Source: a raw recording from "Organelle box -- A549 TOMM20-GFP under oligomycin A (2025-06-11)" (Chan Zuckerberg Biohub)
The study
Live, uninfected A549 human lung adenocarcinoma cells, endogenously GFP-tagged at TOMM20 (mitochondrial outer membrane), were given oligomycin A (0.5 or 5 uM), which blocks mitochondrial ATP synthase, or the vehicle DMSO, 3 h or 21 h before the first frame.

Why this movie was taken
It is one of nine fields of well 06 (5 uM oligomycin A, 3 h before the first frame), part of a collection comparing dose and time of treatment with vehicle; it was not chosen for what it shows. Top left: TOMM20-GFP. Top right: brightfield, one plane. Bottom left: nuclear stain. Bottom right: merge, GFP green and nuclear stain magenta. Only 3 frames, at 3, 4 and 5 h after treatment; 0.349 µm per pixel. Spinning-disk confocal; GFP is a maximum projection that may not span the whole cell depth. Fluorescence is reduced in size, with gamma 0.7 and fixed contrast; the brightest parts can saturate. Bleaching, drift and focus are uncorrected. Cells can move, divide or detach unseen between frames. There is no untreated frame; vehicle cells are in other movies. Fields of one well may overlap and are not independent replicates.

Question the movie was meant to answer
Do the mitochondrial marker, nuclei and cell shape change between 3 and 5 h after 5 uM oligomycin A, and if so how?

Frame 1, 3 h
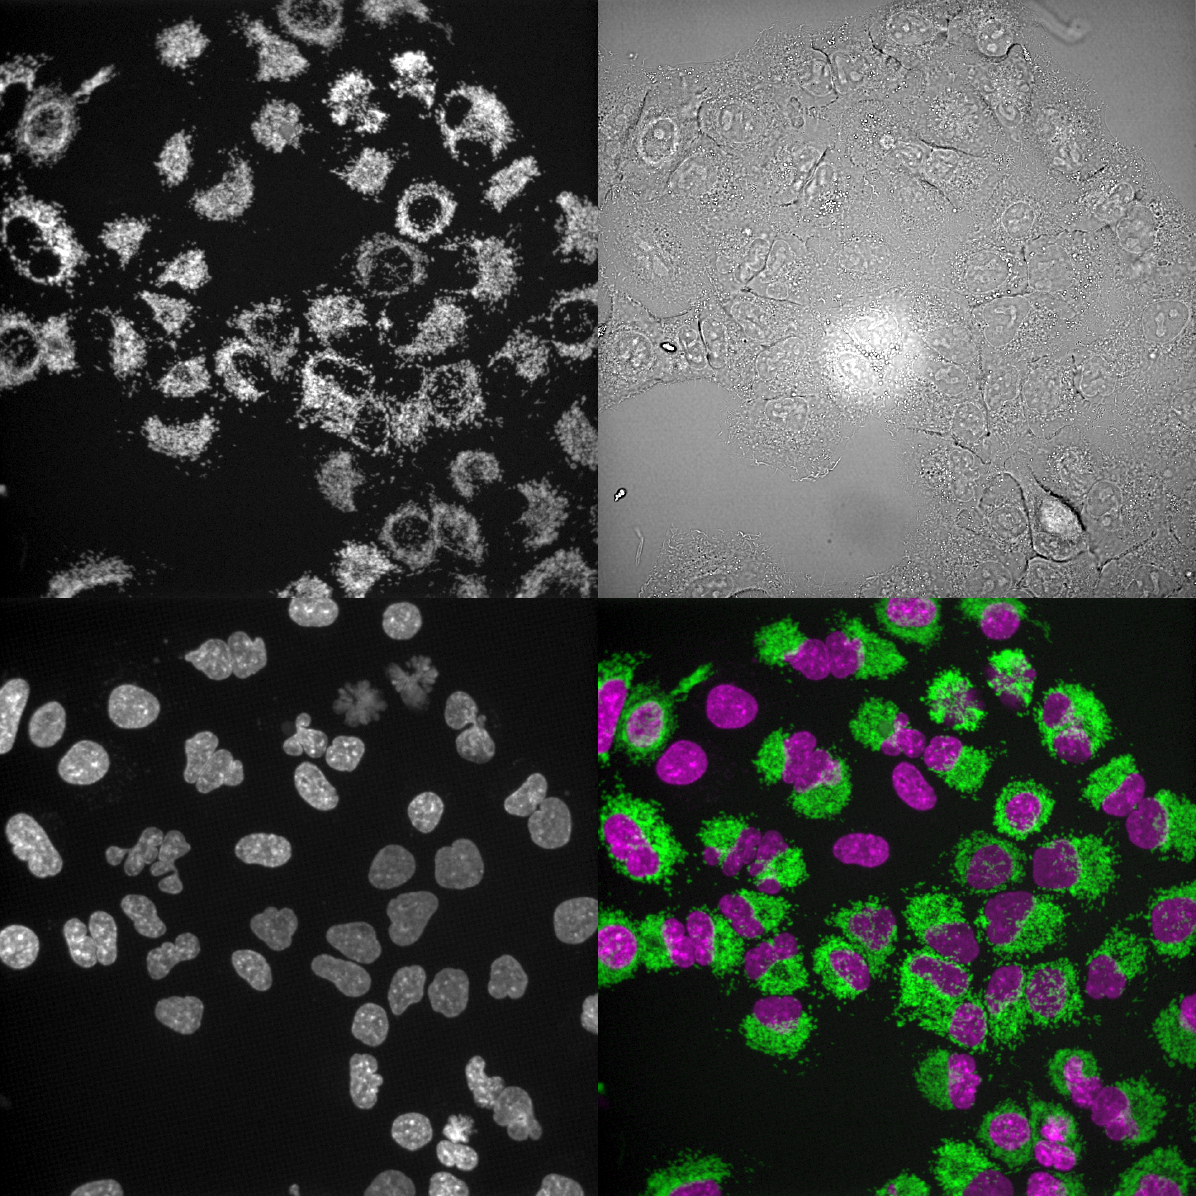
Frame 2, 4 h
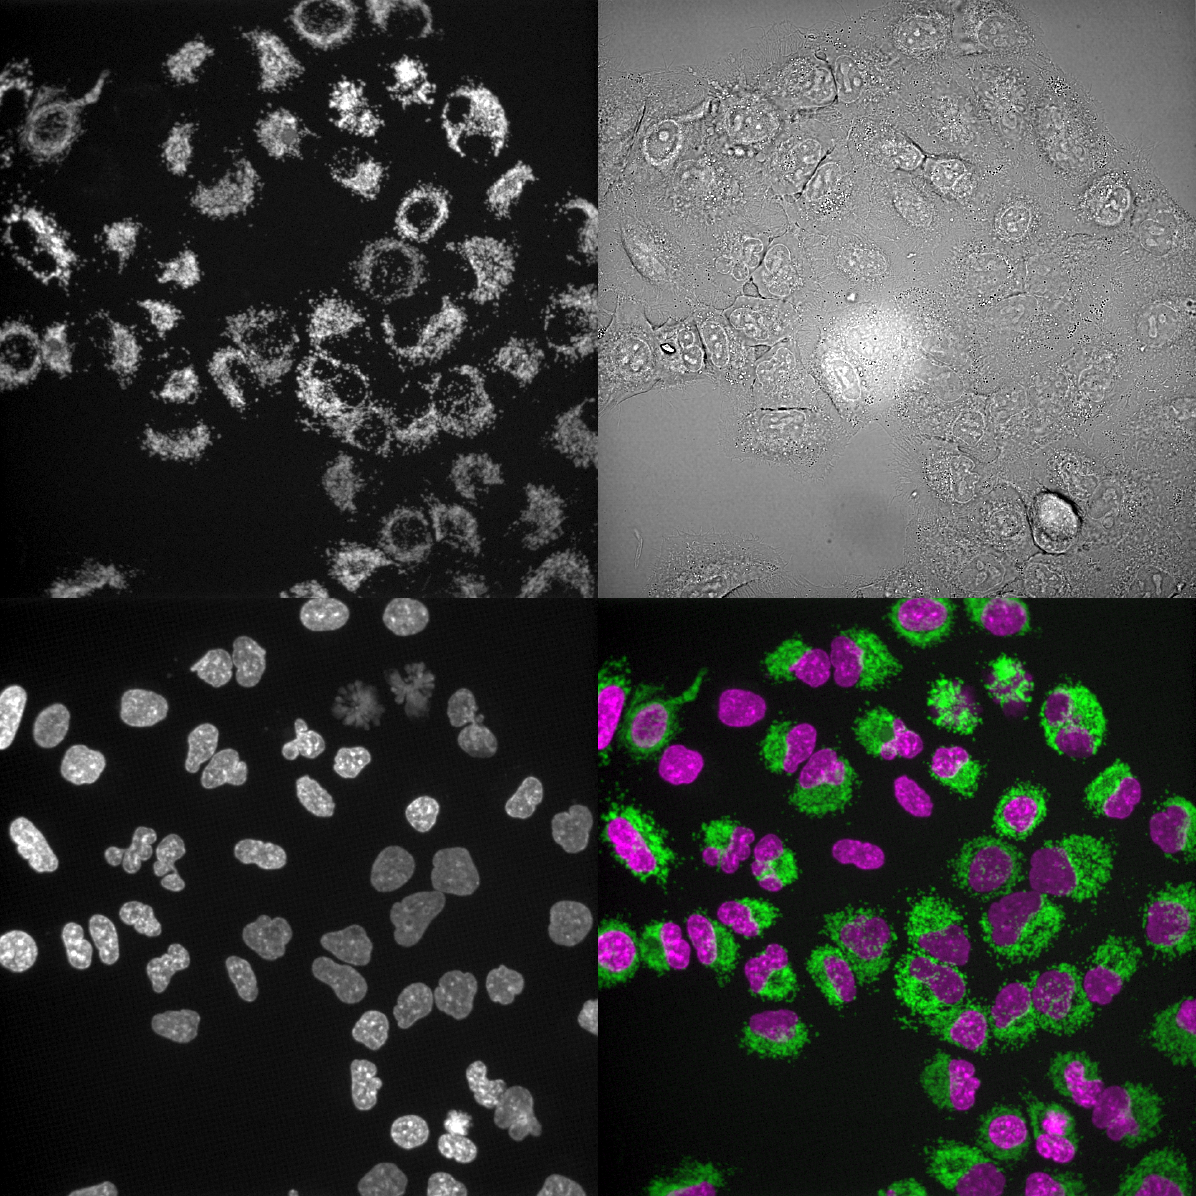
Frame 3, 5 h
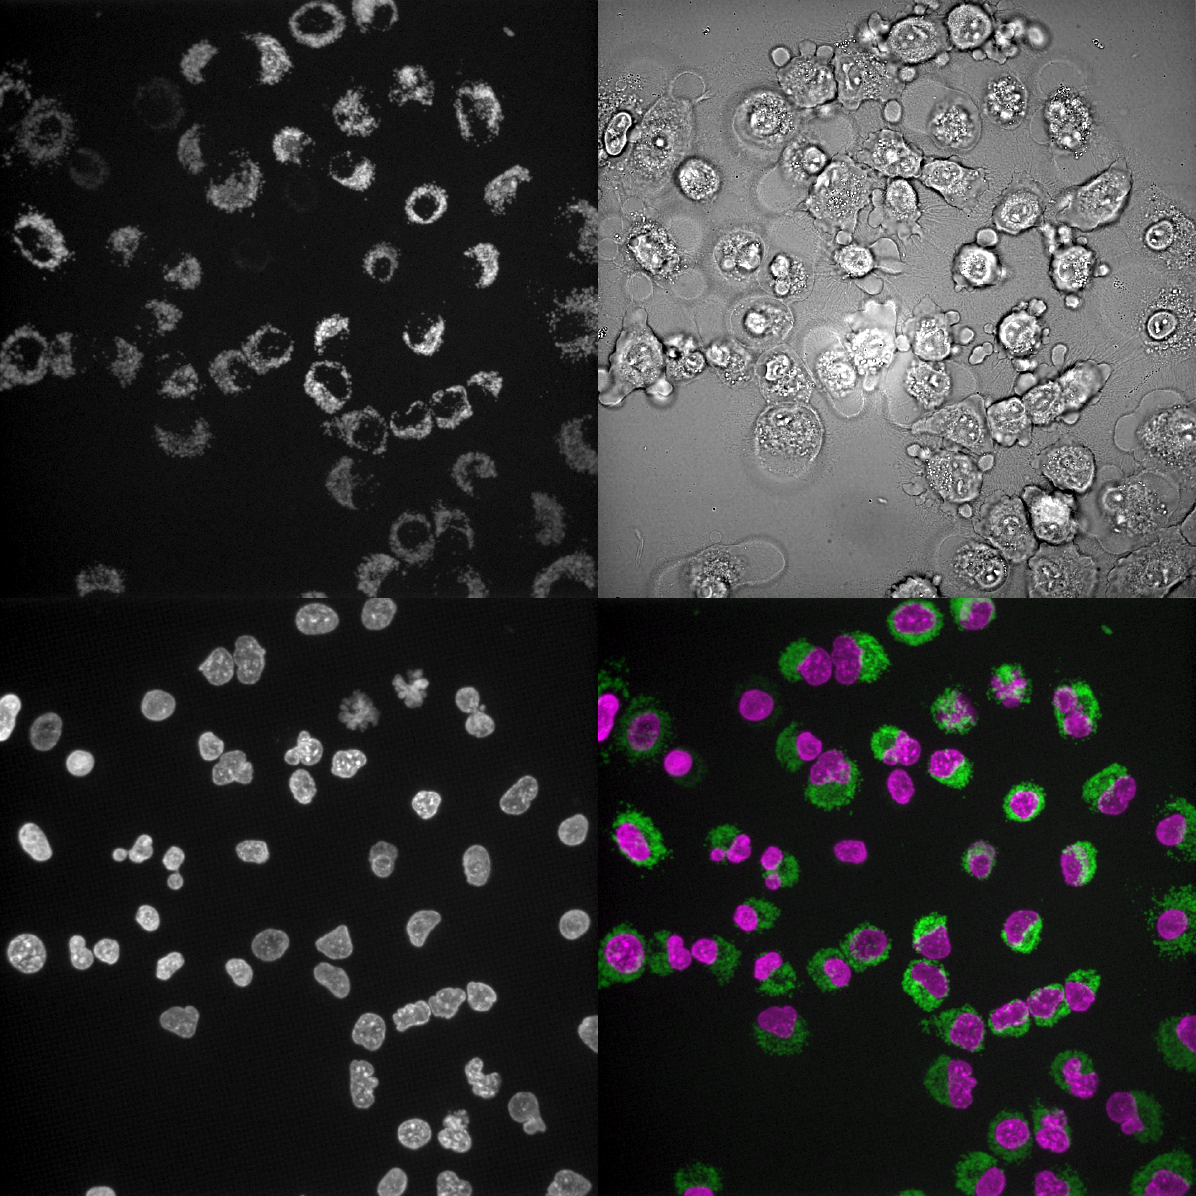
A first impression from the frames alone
Abrupt, near-synchronous collapse between 4 and 5 h in cells that had tolerated oligomycin for 4 h. Most cells are still spread at 4 h. By 5 h nearly all have contracted, lost contacts and formed blebs or clear balloons. Such a common onset is unexpected for a drug present since 3 h before the first frame. According to the notes, vehicle cells contract less, and cells after 21 h of 5 uM or at 0.5 uM contract least. This suggests two hits: cumulative light plus nuclear dye as the trigger, and recent ATP synthase block (a reserve such as ATP or glucose running out, or raised membrane potential and ROS) lowering tolerance. The low response after 21 h would then mean that survivors adapt or are selected. Causation is inferred, with one well per condition.

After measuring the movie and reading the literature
Oligomycin-treated cells collapse together during repeated imaging
Between the second and third hourly pictures, nuclei shrank in 42 of 57 tracked lung cancer cells that had recently been given a high dose of oligomycin, against 16 of 113 in the other wells, and those cells also held more nuclear dye; whether the drug, the light or both set this off was not tested.

The test that would settle the cause, unimaged and unstained wells at 5 h, cannot be run on these data. What follows separates what is seen from what is guessed.

Seen: at 4 h after 5 uM oligomycin A549 cells are flat; at 5 h nearly all in view have drawn in and pushed out blebs or clear balloons. Nuclei shrank in 42 of 57 tracked cells over two fields of this well, against 16 of 113 elsewhere: 8/25 vehicle at 3 h, 3/20 at 0.5 uM, 3/48 after 21 h of 5 uM, 2/20 in 21 h vehicle. Filtering does not matter. Brightfield is a single plane and shows the same, so projection did not make it. "Abrupt" is too strong: nuclei were already 8% smaller at 4 h and two cells had retracted.

The first reader missed that nuclei in this well held about 1.6 to 1.9 times the dye of other wells at the first frame. Oligomycin at this dose is known to make ABCG2-expressing cells retain Hoechst, since the pump depends on mitochondrial ATP (PMC8121950). Whether that operates here is inferred; the dye is unnamed in the record.

The extra dye does not account for the collapse. Pairs matched on dye still differ: 12 v 4 of 13 with vehicle, 9 v 2 of 11 with 0.5 uM, 22 v 3 of 29 with 21 h of 5 uM. The direction holds in every variant, although small tight matches lose significance and the brightfield measure against 3 h vehicle is 11 v 6 of 13, p=0.10.

Dye as the trigger fares badly. Within the 5 uM well, shrunk nuclei had less dye, not more (p=0.023), and in other wells dye does not predict shrinkage (rho 0.04). Only brightfield contraction tracks dye, in two oligomycin wells and not in vehicle. Imaging stress remains favoured because vehicle cells also collapse and because cells 21 h into the same dose are dense and flat with tubular mitochondria. Drug alone, with later recovery, is a serious rival, and a fault of well 06 is open because each condition is one well. Mitochondrial GFP is not required in 4 of 4 GFP-poor cells.

Why 21 h cells are spared (adaptation, selection, drug loss, density) is not separable. There is no source paper. Dye retention, dye phototoxicity and blebbing on ATP loss are each known; I found no report of an oligomycin-enhanced collapse during imaging. The use is practical: compare imaged with unimaged wells before reading such collapse as drug toxicity.

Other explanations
1. Drug alone, delayed energy failure at 4-5 h (about 28%). For: far stronger with recent 5 uM; dye does not predict shrinkage; blebs of this class are described for ATP depletion (PMC3513597). Against: the 21 h 5 uM field is dense and flat with tubular mitochondria at its first frame, so drug alone needs recovery or repopulation; vehicle cells also collapse (8/25).
2. Fault of well 06: evaporation, medium, heating, uneven dispensing of drug or dye (about 12%). Not excluded; n=1 well. Uneven dye would also explain the dye excess.
3. Dye excess alone as photosensitiser load (about 5%). For: dye is about 1.5-2 times higher. Against: matched pairs and the inverse within-well relation. Dye before the first frame and cytoplasmic dye are not matched.
4. GFP excitation: not required in 4 of 4 GFP-poor cells, a small number.
5. Focus, projection or display: rejected for the collapse; matched cells lose contacts in single-plane brightfield.
About 5% is left for causes not listed.
21 h tolerance: adaptation, selection, drug loss and density (72 v 56 segmented nuclei) are not separated.

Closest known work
Nearest: PMC8121950 (opened). 5 uM oligomycin for 2 h, then Hoechst 33342, restored Hoechst accumulation in ABCG2-expressing 293T cells; 2-DG did not. Same: dose, hours, raised nuclear dye. Differs: other cells, fixed for flow cytometry, no repeated light, no collapse; oligomycin did not affect short-term survival of NCI/ADR-RES cells. Left as new: only the collapse during repeated imaging, larger than dye-matched cells show, and its near absence after 21 h; cause unproven.
PMC3206937 (opened): the glycolysis inhibitor 3BrPA abolishes Hoechst exclusion; no imaging damage.
PMC11468280 (opened): Hoechst live imaging; toxicity at 57 nM, phototoxicity discussed, none detected under its low-dose settings; no respiration inhibitor.
PMC3513597 (opened): review of blebbing after ATP depletion or oxidative stress; no oligomycin-plus-light test in the passages read.
PMC6255871 (opened): glioma cells; ATP under oligomycin depends on fuel. Relevant to the energy-reserve idea only.
Searches for oligomycin worsening light damage found no direct match in titles or abstracts; other hits not opened.

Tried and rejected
Whole-field brightfield texture: confounded by density and focus; used per cell only. Dye predicting nuclear shrinkage: no in the other wells, inverse in mean dye within 5 uM 3 h. Well number as source of higher dye: medians do not rise steadily (238, 273, 229, 254, then 432 and 464 in well 06), but acquisition order is not recorded. Nuclear mean dye rises when nuclei shrink, so only 3 h and 4 h dye was used for matching. GFP loss as rupture: not usable, as GFP also falls in vehicle (0.119 to 0.065). 19 of 189 tracks dropped; result holds unfiltered. Dye comes from 8-bit, gamma-reversed maximum projections, so ratios are approximate. Many pairings were run, uncorrected for multiple tests.

